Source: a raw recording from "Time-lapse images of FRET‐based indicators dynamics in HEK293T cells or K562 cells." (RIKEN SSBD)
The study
The authors test FRET indicators for binding between cells of clustered protocadherins, adhesion proteins involved in neuronal self-recognition. The collection compares original with optimized linkers, and matched with mismatched protocadherin pairs.

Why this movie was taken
It is one of several recordings of a matched pair with optimized linkers. Two separately transfected populations of live human HEK293T cells were mixed and imaged 24 h later (Olympus FV1000 confocal, 60x, one plane). Both express a mouse protocadherin γB2 chimera with EC2-EC3 from γA3, lacking the intracellular domain; one carries donor mTurquoise2 in EC1, the other acceptor Venus in EC5. Two panels show the same 41.4 x 10.8 µm field: top, cyan, donor (405 nm excitation); bottom, yellow, acceptor excited directly at 515 nm (not a FRET channel). 60 frames, about 1.03 s apart, 0 to 60.8 s; 0.069 µm per displayed pixel. Between frames 10 (9.3 s) and 11 (10.4 s) a brief full-power 515 nm pulse was aimed at an undrawn 4.1 µm circle, about 46% from left and 54% from top of each panel, to bleach Venus. Lightly smoothed, enlarged 3x, fixed contrast per channel, no drift or fading correction. Temperature unknown.

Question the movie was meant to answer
Does donor or acceptor brightness at the contact change after the pulse, where, and how does it behave over the following minute?

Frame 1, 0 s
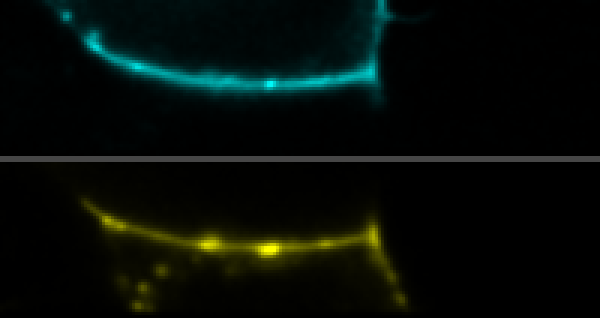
Two HEK293T cells meet along a curved contact about 20 µm long, where protocadherins from one membrane can bind those of the other across the gap. In structural studies, clustered protocadherins pair antiparallel through EC1-EC4, with EC2-EC3 setting much of the specificity. Both cells here carry the same γA3-type EC2-EC3, so they should match. Antiparallel binding would bring mTurquoise2 in EC1 close to Venus in the partner's EC5, letting the excited donor pass energy to Venus and so dimming the donor. Destroying Venus locally tests this: paired donors should brighten there, and the Venus signal should refill only as fast as unbleached molecules move in.

Before the pulse, the donor cell carries mTurquoise2 along the contact and up its side wall, and its neighbour carries Venus along the same line and more faintly on its own free edge. That stronger Venus signal suggests trapping by trans binding, though membrane folds could add to it. The brightest Venus cluster coincides with a donor spot and lies within the target region, probably a patch dense in both partners. Venus puncta inside the acceptor cell are probably endosomes or secretory vesicles. Overlap shows the partners are apposed; it cannot yet show energy transfer.

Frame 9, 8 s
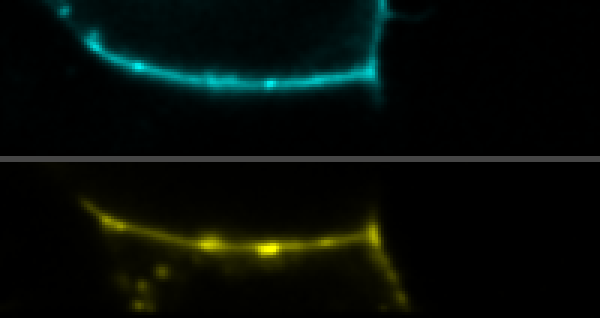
The contact holds steady through these 8 s of baseline, as expected if protocadherins on the two membranes are held in a stable, trapped assembly. The dense patch in the target region keeps its mTurquoise2 spot and Venus cluster in register, with no clear drift, spreading or splitting. Free membrane proteins typically diffuse fast enough for an unanchored cluster to blur within seconds, so something probably holds this one together: trans binding, cis association between neighbours, or simply a membrane fold. Because these chimeras lack the intracellular domain, anchoring through their own tails is unlikely. A fixed patch can still exchange molecules with its surroundings, which only the bleach can show.

Away from the contact, small Venus vesicles shift slightly in the acceptor cell, and a donor spot beyond the contact's end moves a few tenths of a micrometre. Neither channel shows a clear change at the contact, so a sharp local change after the pulse can be judged against this baseline.

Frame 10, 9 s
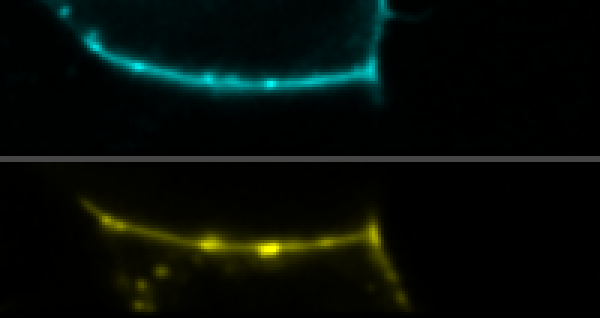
The contact is still at rest in this last frame before the pulse. The dense patch in the target region keeps its mTurquoise2 spot and Venus cluster together, so both partners are in place for the bleaching test.

The one local difference lies at the second Venus-rich patch, a little over 4 µm along the contact and outside the expected target. There, mTurquoise2 that was spread over a broad stretch now shows a compact spot on the donor cell's inner side, while Venus barely changes. A donor-cell vesicle or small membrane fold moving through the focal plane could do this, but a single frame cannot separate that from flicker. Since no acceptor has been bleached, this brightening is not evidence of lost energy transfer. It warns that donor spots can vary on their own, so a real response should appear in the target and coincide with Venus loss.

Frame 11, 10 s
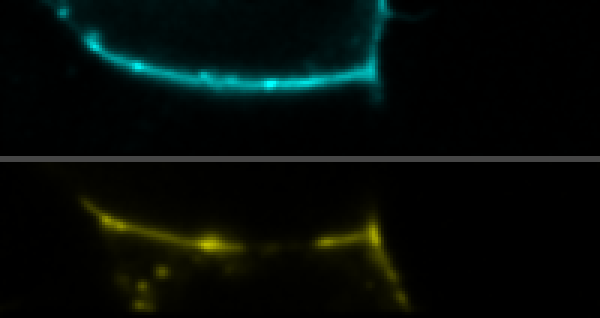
The pulse has destroyed Venus in the acceptor membrane, and the donors facing it at once become about a fifth brighter. Venus falls to roughly a tenth of its earlier level in the core of a gap about 5 µm wide, leaving only a faint remnant of the dense patch; the flanks and vesicles keep most of theirs. mTurquoise2 rises by about 21% over the same stretch, central spot included, against baseline flicker of 1 to 2%, while the donor membrane on either side changes by 2% or less.

This matches lost energy transfer: the bleached protocadherins probably stay bound, but their Venus can no longer drain energy from donors across the gap. A focus change would have altered the flanks too, so it is unlikely. A cyan-emitting Venus photoproduct could contribute, and so could the pulse itself, since yellow excitation has raised CFP and Cerulean fluorescence by 10 to 15% without any acceptor (PMC3072413); mTurquoise2 was not reported there. The gap's sharp edges show that little unbleached Venus has entered by this first frame.

At the second Venus patch, outside the gap, the compact donor spot has dimmed and shifted slightly inward, which favours a moving vesicle or flicker.

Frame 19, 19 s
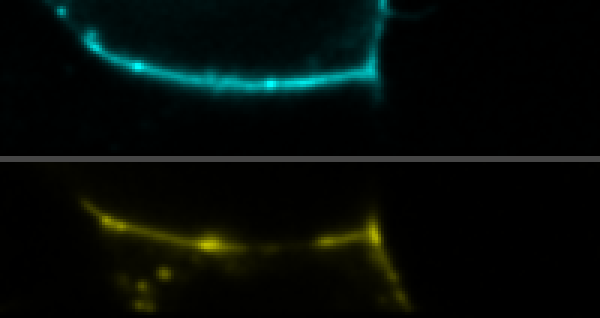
Over the 9 s after the pulse, the acceptor cell barely refills the bleached stretch, so most Venus protocadherins at this contact are exchanging slowly. The edges have not moved. Venus in the gap climbs only from about 11% to 14% of its starting level within 5 s, then stops, and it climbs in the centre as well as near the edges. That pattern suits Venus molecules returning from a reversible dark state, a known cause of false fast recovery (PMC4169462), at least as well as a tiny mobile pool. A membrane protein diffusing at about 0.1 µm² per second, as measured for EGF receptor (PMC6650801), would already have restored a good part of the gap. Trans binding or cis clustering could hold these tail-less molecules back.

The facing mTurquoise2 stays about 21% above baseline, most strongly on the side toward the donor cell's side wall. Persistence while Venus stays absent fits continued loss of energy transfer; a lasting Venus photoproduct is still possible.

The donor spot at the second Venus patch lost its compact form within about a second, supporting a transient vesicle or fold unrelated to bleaching. A faint mTurquoise2 punctum in the donor cell, over 1 µm in from the side wall, brightens from 10 s and fades by 19 s, probably a vesicle passing through focus.

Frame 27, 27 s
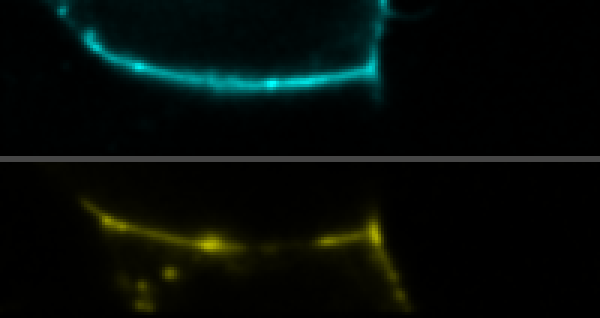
The contact stays in its post-bleach state, with bleached protocadherins still occupying the acceptor membrane 17 s after the pulse. Venus remains nearly absent from the gap, the edges have barely advanced, and the dense patch's remnant is not clearly brighter. Diffusion at 0.1 µm² per second should have refilled roughly half of the gap by now, so the case for a largely immobile pool strengthens. The cause remains open. Mismatched pairs recorded in the same dataset also fail to refill, so slow exchange is not by itself a sign of matched trans binding. Cis clustering is a good candidate, because γB protocadherins, including γB2, pair in cis through EC6 (PMC5106212).

The facing mTurquoise2 shows no clear fall beyond frame-to-frame flicker, and its central spot stays fixed. This fits unquenched donors, but does not show that each keeps the same partner: a donor that swapped onto another bleached acceptor would stay just as bright. Without Venus refilling, we also cannot test whether the donors dim again.

Inside the acceptor cell, one Venus vesicle creeps about 0.4 µm, so the cell's interior is still moving while the contact holds.

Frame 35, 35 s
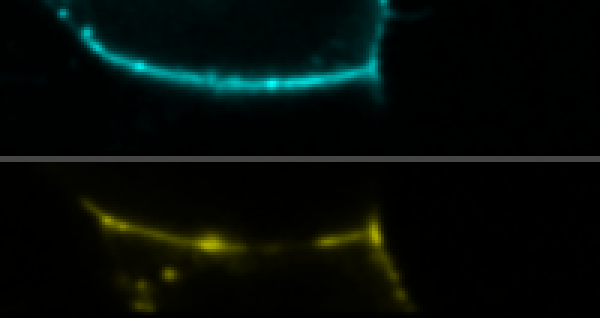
The bleached stretch still has not recovered 25 s after the pulse, so the acceptor protocadherins there remain largely trapped, while the donor cell's membrane traffic carries on beside them. The gap keeps its edges, and the dense patch's Venus remnant changes no more than frame-to-frame flicker. The facing mTurquoise2 and its fixed central spot show no clear fall, as expected while the partners still lack a working acceptor.

Near the corner with the side wall, the donor cell forms a small mTurquoise2 bump on the inner side of the contact at about 30 s. It shifts roughly 1 µm along the membrane, away from the corner, and fades by 34 to 35 s. This is probably a vesicle or small fold passing along the membrane; fusion, detachment or leaving focus could each end it. It lies where Venus survives, so it is not a bleaching response. A separate faint mTurquoise2 punctum about 1 µm inside the donor cell, already weakly visible earlier, becomes clearer, probably a vesicle entering focus.

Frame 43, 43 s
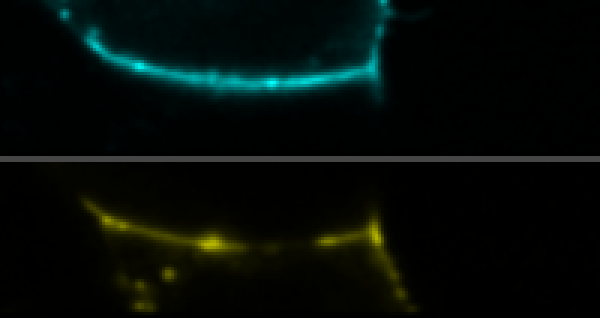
The acceptor protocadherins remain nearly immobile 33 s after the pulse: unbleached Venus neither spreads inward from the gap's edges nor visibly arrives by vesicle. The edges have not advanced by a measurable amount and have only blurred slightly, which implies that most molecules move, very roughly, at 0.003 µm² per second or less, far slower than typical free membrane proteins. The facing mTurquoise2 shows no clear fall and its central spot stays fixed, so the donors probably remain unquenched.

The donor cell is more active at the contact's far end, away from the side-wall corner. There an mTurquoise2-rich spot stays nearly still until about 41 s, then projects as a small bump about 0.4 µm toward the cell's interior by 43 s. This is probably a local fold or edge movement, though a vesicle beside the membrane could look similar. It lies well outside the bleached stretch. The faint punctum about 1 µm inside the donor cell, above the gap's corner-side edge, dims at 37 s and returns by 39 s, staying in place through 43 s. It is probably a vesicle bobbing through focus beside the membrane.

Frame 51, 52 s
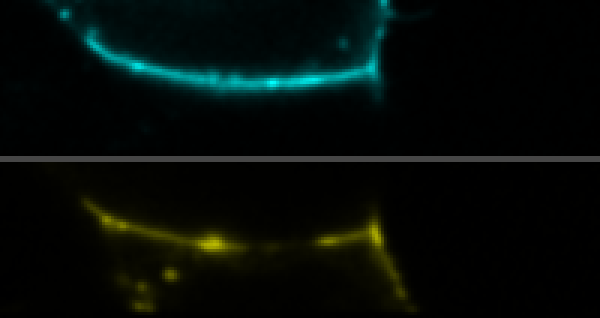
The acceptor protocadherins remain nearly immobile 42 s after the pulse. Venus has not filled the gap, its edges hold, and the dense patch's remnant is no brighter. The facing mTurquoise2 flickers around a level still nearly 20% above baseline, and its central spot stays fixed, as expected for donors whose bound or nearby acceptors are still bleached.

The donor cell's interior is busier. A new mTurquoise2 punctum becomes distinct at about 46 s, roughly 2 µm in from the side wall, then stays within about 0.2 µm through 52 s. It is probably an endosome or secretory vesicle that entered focus and paused; no budding from the contact is visible. The older faint punctum, beside the gap's corner-side edge, sharpens at 46 s about 1 µm inside the membrane. It then appears as a low shoulder against the contact from 47 s, as if a vesicle had moved up to the membrane, though a change of focus is possible.

Two small mTurquoise2 bumps on the donor cell's inner side, one at the second Venus patch and one about 1.5 µm nearer the gap, keep the places they have held since the baseline. They are probably stable folds or docked vesicles and not a bleaching response.

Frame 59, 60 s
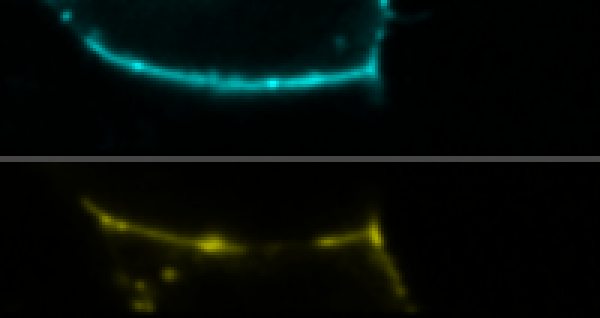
The acceptor protocadherins end this stretch still nearly immobile, about 50 s after the pulse. Unbleached Venus has not refilled the gap and its edges hold. The donor rise has eased from about 21% to 18%, almost entirely at the central spot. Since Venus is still absent, renewed energy transfer is an unlikely cause; fading of the unquenched donors or slow change in the spot itself is more likely.

The donor cell's traffic reaches the contact. At the gap's corner-side edge, the low mTurquoise2 shoulder gives way at 55 to 57 s to a compact bump on the membrane, which persists, while the haze just inside it falls and the local contact brightens by several per cent. Venus there does not rise, so this is probably a donor vesicle docking or fusing, or a membrane fold, and not a bleaching response. A second faint punctum appears inside the bleached contact at 56 s, shifts about 0.5 µm by 57 s, and is gone by 59 s. The punctum nearer the side wall drifts 0.2 to 0.3 µm and dims.

Overall, local Venus loss with an immediate, lasting donor rise supports energy transfer between matched protocadherins. Two mismatched recordings lost as much Venus yet their donors rose by only 0 to 3%, which argues against photoproducts as the main cause.

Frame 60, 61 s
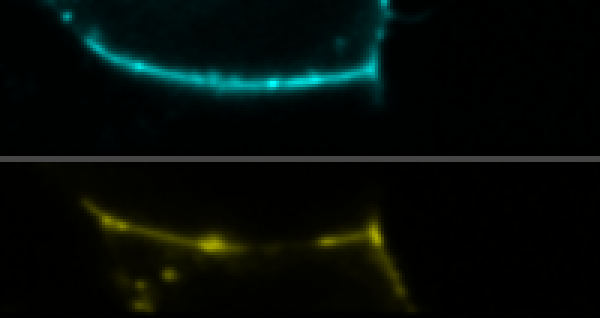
The contact ends the movie in its post-bleach state, with most acceptor protocadherins in the target still not exchanging. Over this last second Venus does not enter the gap, and the dense patch's remnant changes only by flicker. The central mTurquoise2 spot stays fixed, and the donors across the bleached stretch remain about 17% brighter than before the pulse, with the side toward the corner still more than 20% up. The donors therefore stay largely unquenched to the end, as they should while Venus is missing.

On the donor cell's inner side, the bump at the gap's corner-side edge is still in place several seconds after it formed, which fits material attached to the membrane better than a vesicle passing by. Staying put cannot tell a docked vesicle from a small fold, and a fused one would be expected to spread unless its protocadherins were held too. The two older bumps, at the second Venus patch and between it and the gap, show no clear change, and none of the three bears on the bleaching response.

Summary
Two HEK293T cells meet along a curved, roughly 20 µm contact, where protocadherin chimeras with matching EC2-EC3 can bind antiparallel across the gap and bring mTurquoise2 near the partner's Venus. From 0 to 9 s, both proteins hold steady along the contact, with a dense patch of both in the target. By 10 s, the pulse has destroyed about 90% of Venus in the core of a gap about 5 µm wide, and the facing donors are about 21% brighter while the donor membrane on either side is unchanged, as expected if paired donors stop losing energy to Venus. From 10 to 61 s, the gap barely refills and the donor rise eases only to about 18%, mostly at the central spot. Most acceptors there therefore exchange very slowly, perhaps held by cis clustering, trans binding or both. Meanwhile the donor cell's membrane stays active: a bump travels along the contact at 30 to 35 s, a punctum appears deeper inside at 46 s, and a bump forms on the contact at the gap's edge at 55 to 57 s and stays.

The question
Largely answered. Between 9 and 10 s, Venus drops to about 11% in the target stretch while largely surviving on both sides. It recovers only to about 14% within 5 s, then stays there. The donor jumps over the same stretch, central spot included, against 1 to 2% flicker, and stays up for 50 s. Three other matched recordings show donor jumps of about 12 to 18%, whereas two mismatched recordings with equal Venus loss show 0 to 3%. This supports energy transfer between matched protocadherins on the two cells and makes a Venus photoproduct, or donor activation by the pulse as reported for CFP and Cerulean (PMC3072413), unlikely as the main cause. The control sample is small, expression differs between cells, and an acceptor-only bleach would still be useful.

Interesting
1. Acceptors without an intracellular domain hardly exchange for 50 s, and they hardly exchange in the two mismatched recordings either. Matched trans binding is therefore not needed for the slow refilling. Cis pairing through EC6, found in γB2 (PMC5106212), is one candidate. I am confident of the slow refilling, but not its cause. Bleaching Venus on the free edge and using cis-interaction mutants would separate the options.

2. Donor puncta inside the donor cell (46 to 61 s) have no visible Venus counterpart, and the acceptor cell's Venus vesicles lack visible mTurquoise2. Each cell may traffic its own protein without pulling in its partner. Confidence is low to moderate, because internal signals are faint and acidic compartments dim Venus. Surface labelling, endosome markers and pH-resistant tags would test this.

3. A faint donor punctum about 1 µm inside the membrane at 46 s is followed by a low shoulder and then, at 55 to 57 s, a lasting bump on the contact at the gap's corner-side edge, with no rise in Venus. It could be a vesicle delivering donor to the contact, or a fold. That the bump forms is fairly clear; its link to the punctum and its identity are not. A separate membrane dye and a pH-sensitive tag, with faster z-stacks, would distinguish them.

